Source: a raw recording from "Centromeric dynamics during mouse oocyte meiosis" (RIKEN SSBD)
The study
A collection of confocal time-lapses of mouse oocytes in meiosis, concerned with SUMO, PIAS ligases, Sgo2 and PP2A at centromeres, and with centromeric cohesion. Other recordings in it show the same fusion or mNeonGreen-CENP-C.

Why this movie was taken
It is one of several recordings of oocytes expressing mNeonGreen-PIAS1(dn), the dominant-negative C350S form of the SUMO ligase PIAS1. Green is that fusion; magenta is H2B-mCherry, marking chromosomes. There is one fluorescence panel and no transmitted light. Each frame is a maximum projection of 10 planes 2.7 µm apart, so depth is lost and objects at different heights can overlap. There are 45 frames, about 20.1 min apart, from 0 to 882.5 min; 0.068 µm per pixel, field 30 µm. The meiotic stage at the first frame is not recorded, and no treatment during filming is stated. Jumps of the whole field are probably the microscope re-centring on the chromosomes. Images are smoothed, gamma 0.8, with fixed contrast per channel; a weak channel may show mostly background, and bleaching is uncorrected. The recording was not selected for what it shows and may be uneventful.

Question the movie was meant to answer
Where is the PIAS1(dn) fusion relative to the chromosomes over time, and how do the chromosomes behave in an oocyte expressing it?

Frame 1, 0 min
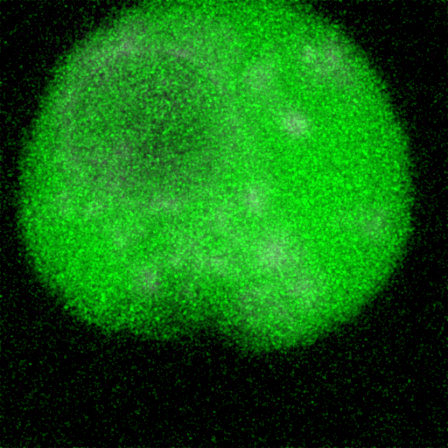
This is a fully grown mouse oocyte still in prophase I, with its nucleus, the germinal vesicle, intact. The fusion-filled body is about 26 µm across, the size of a germinal vesicle and far smaller than the whole oocyte of roughly 75-80 µm, so its edge is the nuclear boundary and the dark surroundings are cytoplasm. mNeonGreen-PIAS1(dn) is concentrated throughout the nucleoplasm, as expected of a nuclear SUMO ligase. It is weaker over a rounded zone that H2B-mCherry outlines as a nearly complete ring about 11 µm across, so this zone is the nucleolus wrapped in chromatin. This resembles the surrounded-nucleolus arrangement, which in other mouse oocytes goes with transcriptional silencing and readiness to resume meiosis (PMC10380668). The remaining chromatin lies in loose patches outside the ring; bivalents have not condensed into separate bodies. The fusion shows no clear enrichment on chromatin, although a nucleoplasm this bright could hide a small centromeric pool.

In other work, Cdk1 activation dissolves the envelope, chromosomes condense and a spindle aligns them; separase then cuts arm cohesin at anaphase I, while Sgo2-PP2A protects centromeric cohesin until meiosis II. The C350S mutant should compete with active PIAS1, testing whether SUMOylation supports these steps. The notch in the nuclear margin may be an early sign of envelope breakdown, since microtubules can indent the envelope beforehand, but one frame cannot distinguish this from a stable fold.

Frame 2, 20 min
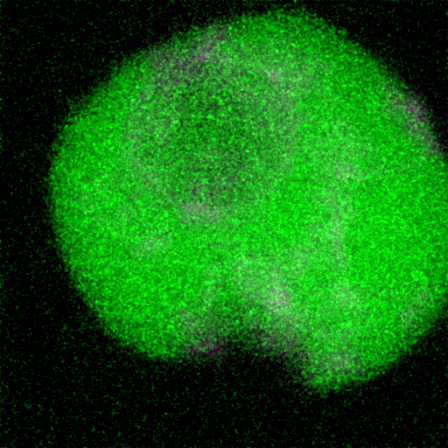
The oocyte is still in prophase I, with an intact nuclear envelope. mNeonGreen-PIAS1(dn) still fills the nucleoplasm and stops as sharply as before at the dark cytoplasm, whereas a permeabilised envelope would let most of it dilute into a far larger volume. The envelope has changed shape a little: its notch deepens from about 1.5 to 2.5 µm. In other mouse oocytes, dynein and its adaptor gather at envelope invaginations where microtubule-organising centres are being stretched before breakdown (PMC4501430). That is possible here, but microtubules are unlabelled, the change is small, and nuclear rotation could simply expose more of a stable fold.

The H2B-mCherry ring around the nucleolus persists, so the chromatin shell has not come apart. Outside it the chromatin now reads as strands and clumps, some along the nuclear margin and beside the notch, but it is hardly brighter or more contrasted than at the start. Condensation may be beginning, or the same chromatin is seen from another angle. No separate bivalents are resolved, and the fusion still shows no chromosomal enrichment.

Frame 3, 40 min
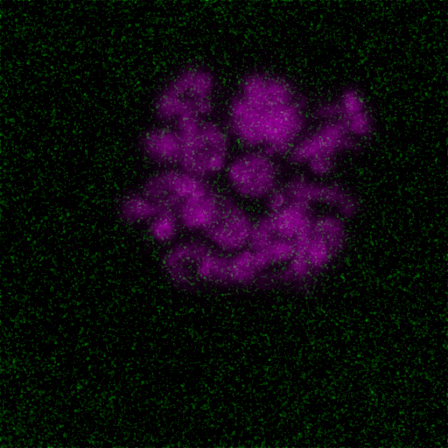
The oocyte has resumed meiosis: its germinal vesicle broke down between 20 and 40 min. mNeonGreen-PIAS1(dn) no longer fills a bounded nucleus and has fallen to a faint speckle across the field, only slightly above the cytoplasm before breakdown. Release into a cytoplasm roughly 25 times larger in volume could explain most of this loss, though degradation may contribute; bleaching alone would not explain it so quickly. The deeper notch preceded breakdown, but whether it was part of the process cannot be told.

The chromatin shell around the nucleolus is gone. No ring remains, so the nucleolus has probably been dismantled as its chromatin was withdrawn into chromosomes. These have condensed and gathered into a cluster about 16 µm wide, well inside the former 26 µm nucleus. H2B-mCherry now marks compact rods, rounded bodies and ring-like shapes, probably bivalents held by chiasmata, although several overlap. Cdk1 and condensin probably drive the compaction, while actin or newly forming microtubules could draw the chromosomes together; none of these is labelled. No fusion foci stand out on the chromosomes, so any centromeric pool is below detection here. The bivalents are not yet aligned, consistent with early prometaphase I.

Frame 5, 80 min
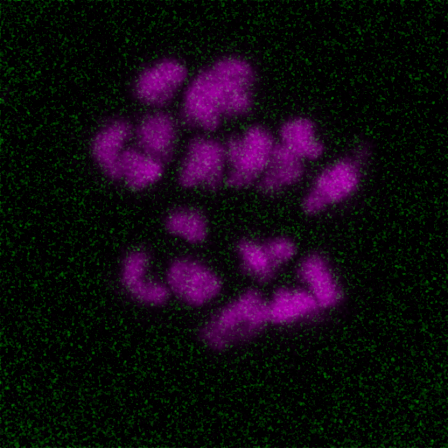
The oocyte is progressing through prometaphase I. Its chromosomes compact further and separate into distinct bodies, while the group spreads from about 16 to 19-20 µm. The crowded chromatin has already opened into separate bodies by 60 min. By 80 min H2B-mCherry is brighter and smoother-edged, as continued condensin-driven compaction would produce. About 16-17 bodies can be told apart, compatible with the 20 bivalents of a mouse oocyte given overlap. Their curved, two-lobed and oval shapes fit homologues still joined by chiasmata, so condensation and individualisation proceed despite PIAS1(dn).

In other mouse oocytes, a growing ball of microtubules carries chromosomes outward to its surface before they congress. That probably explains the spreading and the chromatin-poor gap between two groups here, although flattening or rotation of the cluster could look similar in projection. No metaphase plate has formed. mNeonGreen-PIAS1(dn) remains faint and diffuse, without repeated foci on the bivalents that would indicate centromeric enrichment.

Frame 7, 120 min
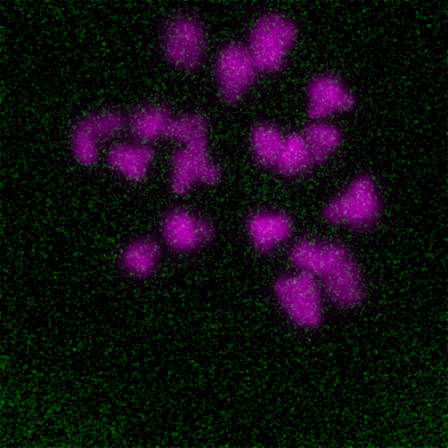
The oocyte remains in prometaphase I, with its bivalents moving apart rather than congressing. The group lengthens from about 20 to 23 µm by 100 min, then is about 21 µm in both directions at 120 min, so its spread is changing shape rather than simply growing. The overlapping pair at one edge resolves into two bodies, and the central row splits, leaving a chromatin-poor corridor. Bivalents also shift and turn relative to their neighbours, which whole-group rotation alone would not explain. This fits the earlier idea of chromosomes carried to the surface of a microtubule ball, before stable biorientation.

H2B-mCherry still resolves about 17-18 bodies. Several look triangular or pointed, possibly from early kinetochore pulling or simply a new viewing angle. None clearly splits into separated homologues. mNeonGreen-PIAS1(dn) still forms no repeated chromosomal foci. Its slight brightening at the field margin, away from the chromosomes, may be cytoplasmic fusion or background.

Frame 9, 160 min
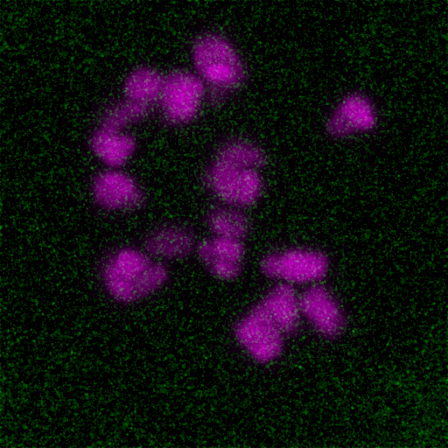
The oocyte is still in prometaphase I, about two hours after envelope breakdown, and its bivalents keep rearranging without forming a plate. At 140 min several lie in a row across the middle of the group; by 160 min that row has gone, leaving a curved chain along one side, a short central column and a cluster at one end. One bivalent near the opposite edge becomes isolated: the clear gap to its nearest neighbour grows from about 1.5 to nearly 5 µm. The group as a whole remains about 19-22 µm across.

In other mouse oocytes, bivalents form a belt around the elongating spindle at about this stage. The chain could be part of one, but the central column fits a rotating or rearranging shell equally well. The isolated bivalent may simply be lagging.

About 17-19 H2B-mCherry bodies remain distinguishable, none clearly split into homologues. Their long axes lack a common direction, arguing against widespread biorientation. mNeonGreen-PIAS1(dn) still shows no repeated chromosomal foci.

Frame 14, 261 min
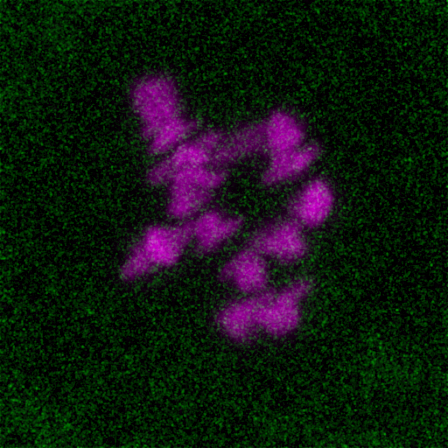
The bivalents are beginning to come under tension and congress, so the oocyte is moving into late prometaphase I, about 3.5-4 h after envelope breakdown. From 201 to 241 min they gather into a loose band, and many become elongated or tapered with their long axes sharing an oblique direction across it. That order was missing at 160 min. Kinetochore fibres pulling homologues toward opposite poles against intact chiasmata would stretch them this way, although the spindle is unlabelled.

The group shrinks from about 19 × 22 to 14 × 18 µm. Outlying bivalents persist until 241 min, when one still lies 3-4 µm clear of the band; none is isolated at 261 min, so it probably joined the group, though it could have left the imaged volume. The chromatin-poor centre at 261 min suggests a tilted belt around the spindle rather than a tight plate.

No H2B-mCherry body clearly splits into homologues. mNeonGreen-PIAS1(dn) still shows no chromosomal foci, only a slightly brighter diffuse signal.

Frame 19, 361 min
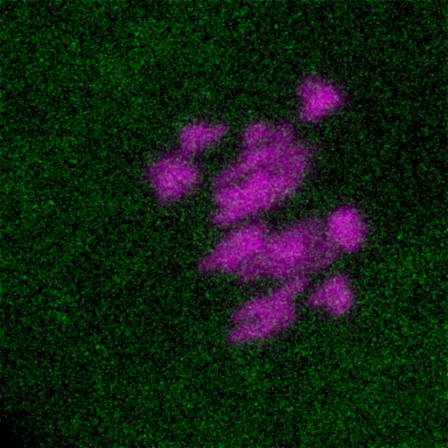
The oocyte stays in late prometaphase I, about 5.5 h after envelope breakdown: bivalents are under tension but have not settled into a plate. At 301 min most crowd into a narrower oblique band, but by 321 min the group has opened again, and at 361 min it still spans about 15 × 18 µm. The central bivalents look more stretched and parallel, as expected when sister kinetochore pairs are pulled toward opposite poles against intact chiasmata. At least three others lie apart, one displaced along this shared axis, perhaps unstably attached or still oscillating. A tilting belt could explain some of the opening. Whether PIAS1(dn) delays congression cannot be judged without a control.

No separated homologue sets appear, so anaphase I has not begun. mNeonGreen-PIAS1(dn) remains diffuse, without chromosomal foci, and is somewhat weaker around the chromosomes, possibly because the spindle excludes cytoplasm. A dark corner roughly along the stretch axis may be the oocyte edge; if so, the chromosomes are nearing the cortex.

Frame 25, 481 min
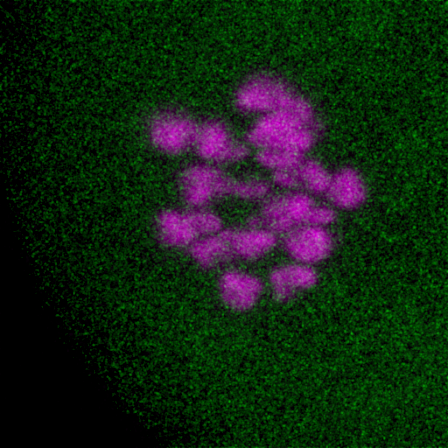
The oocyte gathers its bivalents into their narrowest band so far, then the view of it changes, while the chromosomes come closer to the cortex; it is in late prometaphase I or a loose metaphase I, up to about 7.5 h after envelope breakdown. The outlying bivalent along the stretch axis rejoins the others by 381 min, and by 401 min they occupy an uneven oblique band about 16 × 12 µm. By 481 min the group is rounder, about 14 × 16 µm, with a chromatin-poor centre. Many bodies now look round rather than stretched, probably because the belt has turned toward an end-on view; lost tension or the start of anaphase is also possible. About 18-20 bodies remain countable, near the expected 20 bivalents, so wholesale homologue separation is not evident.

The dark corner was indeed the oocyte edge: mNeonGreen-PIAS1(dn) stops there, so much of its diffuse signal is cytoplasmic, still without chromosomal foci. The gap from chromosomes to edge falls from about 14-15 to 7 µm, consistent with spindle migration, which in other mouse oocytes depends on actin, although depth is lost in projection.

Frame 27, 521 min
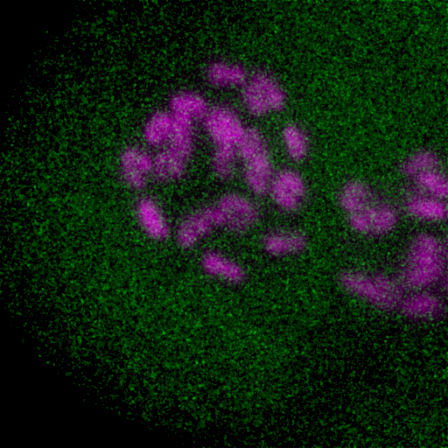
The oocyte has entered anaphase I between 501 and 521 min, about 8 h after envelope breakdown. At 501 min some 19-20 H2B-mCherry bodies still form one group, so anaphase was not yet evident at 481 min. By 521 min there are two groups: one of about 15-17 bodies near the oocyte edge, and another with at least 7-8 more, cut off by the field. The total exceeds 20 bivalents and many bodies are thinner rods, as expected if separase has cut arm cohesin and released the homologues. PIAS1(dn) at this level therefore does not block homologue separation.

The outer set forms an open ring, perhaps seen obliquely around the spindle axis. Its count is consistent with sister pairs staying joined, but overlap prevents certainty. Cytokinesis seems to start at the same time: the rounded margin beyond the outer set looks like a polar-body bulge, and on one flank a wedge with about half the fusion signal cuts in at its base, probably one side of the ingressing furrow. mNeonGreen-PIAS1(dn) surrounds both sets diffusely, without repeated chromosomal foci.

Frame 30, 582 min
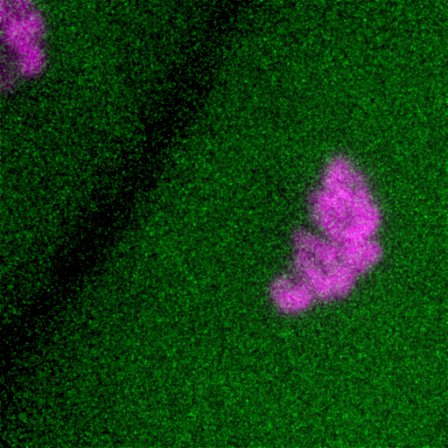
The oocyte completes anaphase I segregation and begins dividing its cytoplasm. The homologue sets separate fastest between 521 and 542 min, their gap growing from about 2 to 16 µm, probably through spindle elongation. It reaches about 26 µm by 562 min and is nearer 20 µm at 582 min, so elongation has ended; the sets may recoil as the furrow closes, or one may tilt out of the plane. No chromatin bridges or laggards remain visible between them, so PIAS1(dn) does not detectably block homologue resolution here.

At 562 min a broad band poor in mNeonGreen-PIAS1(dn) crosses between the sets; by 582 min it is narrower and straighter. This is probably the furrow boundary between oocyte and first polar body, which supports the earlier bulge reading; abscission cannot be judged.

The oocyte's retained chromosomes close from an open ring into a mass about 8 × 11 µm, as in telophase I, too crowded to assess sister cohesion. The fusion looks brighter in the cytoplasm, perhaps from continued translation or a changed imaging depth, but forms no chromosomal foci.

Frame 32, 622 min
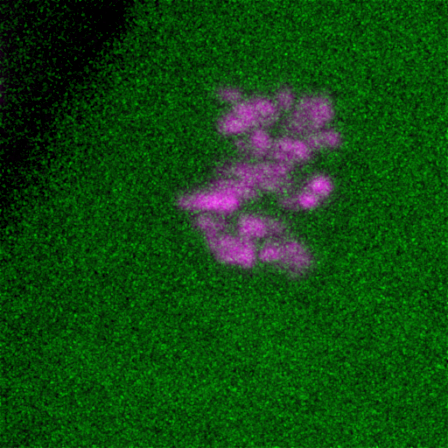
The oocyte appears to go straight from telophase I into prometaphase II: its retained chromosomes reopen without forming a nucleus. H2B-mCherry's compact 8 × 11 µm mass loosens into irregular arms by 602 min. By 622 min it resolves into about 14-17 separate bodies spread over 11 × 13 µm. mNeonGreen-PIAS1(dn), which filled the germinal vesicle, does not reaccumulate around them, supporting the absence of an import-competent envelope. In other oocytes, residual and then rising Cdk1 activity keeps chromosomes condensed while a second spindle assembles; that probably explains the spreading here.

No plate has formed. The count does not exceed 20, so widespread sister separation is not evident, although overlap could hide single chromatids. One two-lobed body may be a sister pair seen clearly. The fusion shows no centromeric foci.

The polar body's chromosomes leave the field. The retained chromosomes lie about 7-8 µm from the oocyte edge, versus 11-12 µm at 602 min, perhaps reflecting spindle movement back toward the cortex.

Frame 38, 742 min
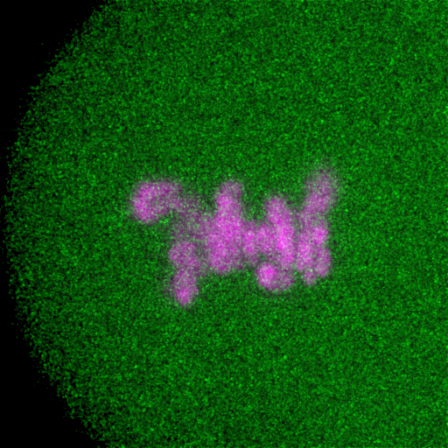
The oocyte enters a metaphase II-like state: by 642 min its chromosomes have congressed into a band about 14 µm long, probably a second-spindle plate seen nearly edge-on. Rotation may make the change since 622 min look more abrupt. Many chromosomes lie across the band, as expected if sister kinetochores are pulled toward opposite poles against remaining cohesion. The band points toward the nearby cortex, so the unlabelled spindle probably lies parallel to it, as in other mouse oocytes.

Through 742 min the band persists but stays ragged, with different chromosomes protruding or briefly lying apart; the looser look at 742 min is within that fluctuation. No two sister sets emerge, consistent with metaphase II arrest. Two parallel rods apparently joined at one end at 682 min could be sisters held at their centromere, but crowding prevents a general test of cohesion.

Polar-body chromatin reappears beyond the oocyte edge at 642-702 min, confirming that both sets remain apart. mNeonGreen-PIAS1(dn) stays diffuse, without centromeric foci.

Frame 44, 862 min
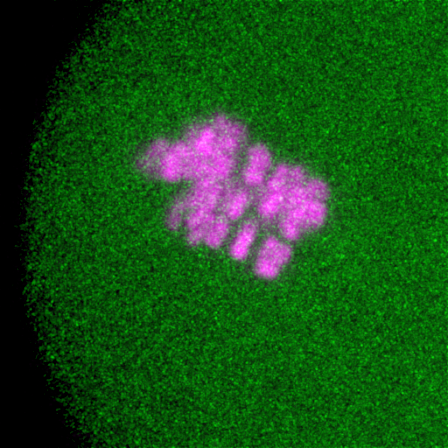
The oocyte remains in a metaphase II-like state, its chromosomes held in a restless plate now for more than three and a half hours. The two chromosomes lying off the band at 742 min are gathered in by 762 min, and the band narrows to about 7 µm at 822 min before loosening again to roughly 8-9 µm. Opposing kinetochore pulls probably keep correcting chromosome positions, although tilt of the unlabelled spindle could also change the apparent width.

By 862 min the band has tilted by about 30°, and its chromosomes still lie mostly across it, suggesting that plate and spindle turned together. Several short rods now stand apart; they could be whole chromosomes freed from overlap or single chromatids released by cohesion loss, and projection cannot distinguish these. No two sets move apart, so anaphase II is not evident.

The chromosomes stay 7-8 µm from the oocyte edge, and mNeonGreen-PIAS1(dn) remains diffuse, without centromeric foci.

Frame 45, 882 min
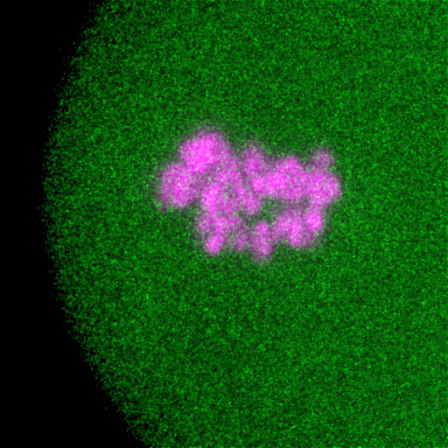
The oocyte ends the recording in its metaphase II-like state, about four hours after the plate first formed, with no sign of anaphase II. The plate turns back toward its earlier orientation, undoing much of the 862 min tilt, so plate and spindle are probably rocking rather than rotating steadily.

The short rods that stood apart at 862 min no longer form a distinct row, and the chromosomes regroup within about 12 × 9 µm. This favours transient spacing or a changed view over progressive chromatid release, but crowding still prevents a test of centromeric cohesion. A small chromatin-poor gap opens between two rows at the end farther from the cortex. The rows remain linked around it, so this is probably a tilted plate seen partly face-on; one frame cannot exclude the very start of separation.

mNeonGreen-PIAS1(dn) remains diffuse in the cytoplasm. Overall, this oocyte completes meiosis I while expressing the fusion, whose only visible concentration was in the germinal vesicle; without controls, subtler effects on timing or alignment remain unknown.

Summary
Mouse oocyte meiosis I separates homologues that chiasmata and arm cohesion hold together until separase cuts the cohesin; in other work, protected centromeric cohesion keeps sisters paired until meiosis II. This oocyte began in prophase I, with mNeonGreen-PIAS1(dn) filling an intact germinal vesicle and a chromatin ring about 11 µm across around the nucleolus. Breakdown followed between 20 and 40 min, dispersing the fusion and dismantling the ring. H2B-mCherry showed bivalents condensing and individualising by 80 min, spreading to about 21-23 µm around 100-120 min, acquiring shared orientation and apparent stretch from 201 to 361 min, and narrowing to a 16 × 12 µm band by 401 min. The chromosomes also neared the cortex, fitting spindle migration. Anaphase I began between 501 and 521 min, about 8 h after breakdown. The sets separated to about 26 µm by 562 min, and a probable furrow boundary crossed between them. The retained chromosomes reopened by 622 min without visible nuclear reformation and formed a metaphase II-like band by 642 min. It persisted to 882 min without evident anaphase II.

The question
The movie largely answers where the fusion is. mNeonGreen-PIAS1(dn) is concentrated in the germinal vesicle at 0 and 20 min, without chromatin enrichment, and diffuse in the cytoplasm from 40 min. No repeated chromosomal or centromeric foci appear at 120, 361, 622 or 882 min, whereas mNeonGreen-CENP-C in companion oocytes gives some 25-60 clear chromosomal spots per frame after breakdown; a small pool could still hide in nuclear or cytoplasmic signal. Chromosomes condense, come under probable tension, segregate in anaphase I (521-562 min) and enter a metaphase II-like state (642-882 min). This level of fusion therefore did not prevent meiosis I. The breakdown-to-anaphase time is not obviously delayed: two CENP-C oocytes took roughly 7-10 h. Effects on SUMOylation or centromeric cohesion, and subtle ones on alignment, remain unanswered without more matched oocytes, spindle and kinetochore markers, or resolved sister chromatids.

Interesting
1. The bivalent band stayed uneven before anaphase I, and outliers persisted at 361 min. This is unlikely to be a distinct PIAS1(dn) effect: a CENP-C oocyte had a band about as broad (17 × 12 µm) shortly before anaphase, another PIAS1(dn) oocyte formed a tighter plate (16 × 10 µm), and tilt alters the apparent width. Measuring kinetochore positions along the spindle in 3D, in matched oocytes with mNeonGreen alone or wild-type PIAS1, would test it.

2. The metaphase II band stayed ragged and changed tilt, with short rods briefly apart at 862 min. Ordinary spindle rocking is likely; weakened centromeric cohesion is possible but poorly supported, since the rods regrouped. Chromosome spreads or CENP-C imaging could count paired and single chromatids and measure sister-centromere spacing.

3. Cytoplasmic fusion signal rose from very faint at 60-120 min, through prometaphase I, to clear at 622 and 882 min. Two other PIAS1(dn) oocytes show a similar rise, so a chance change of imaging depth is unlikely to be the whole cause. Continued translation could expose later stages to more mutant protein than early prometaphase. Blotting timed oocytes, or imaging a co-injected stable reference protein, would test this.

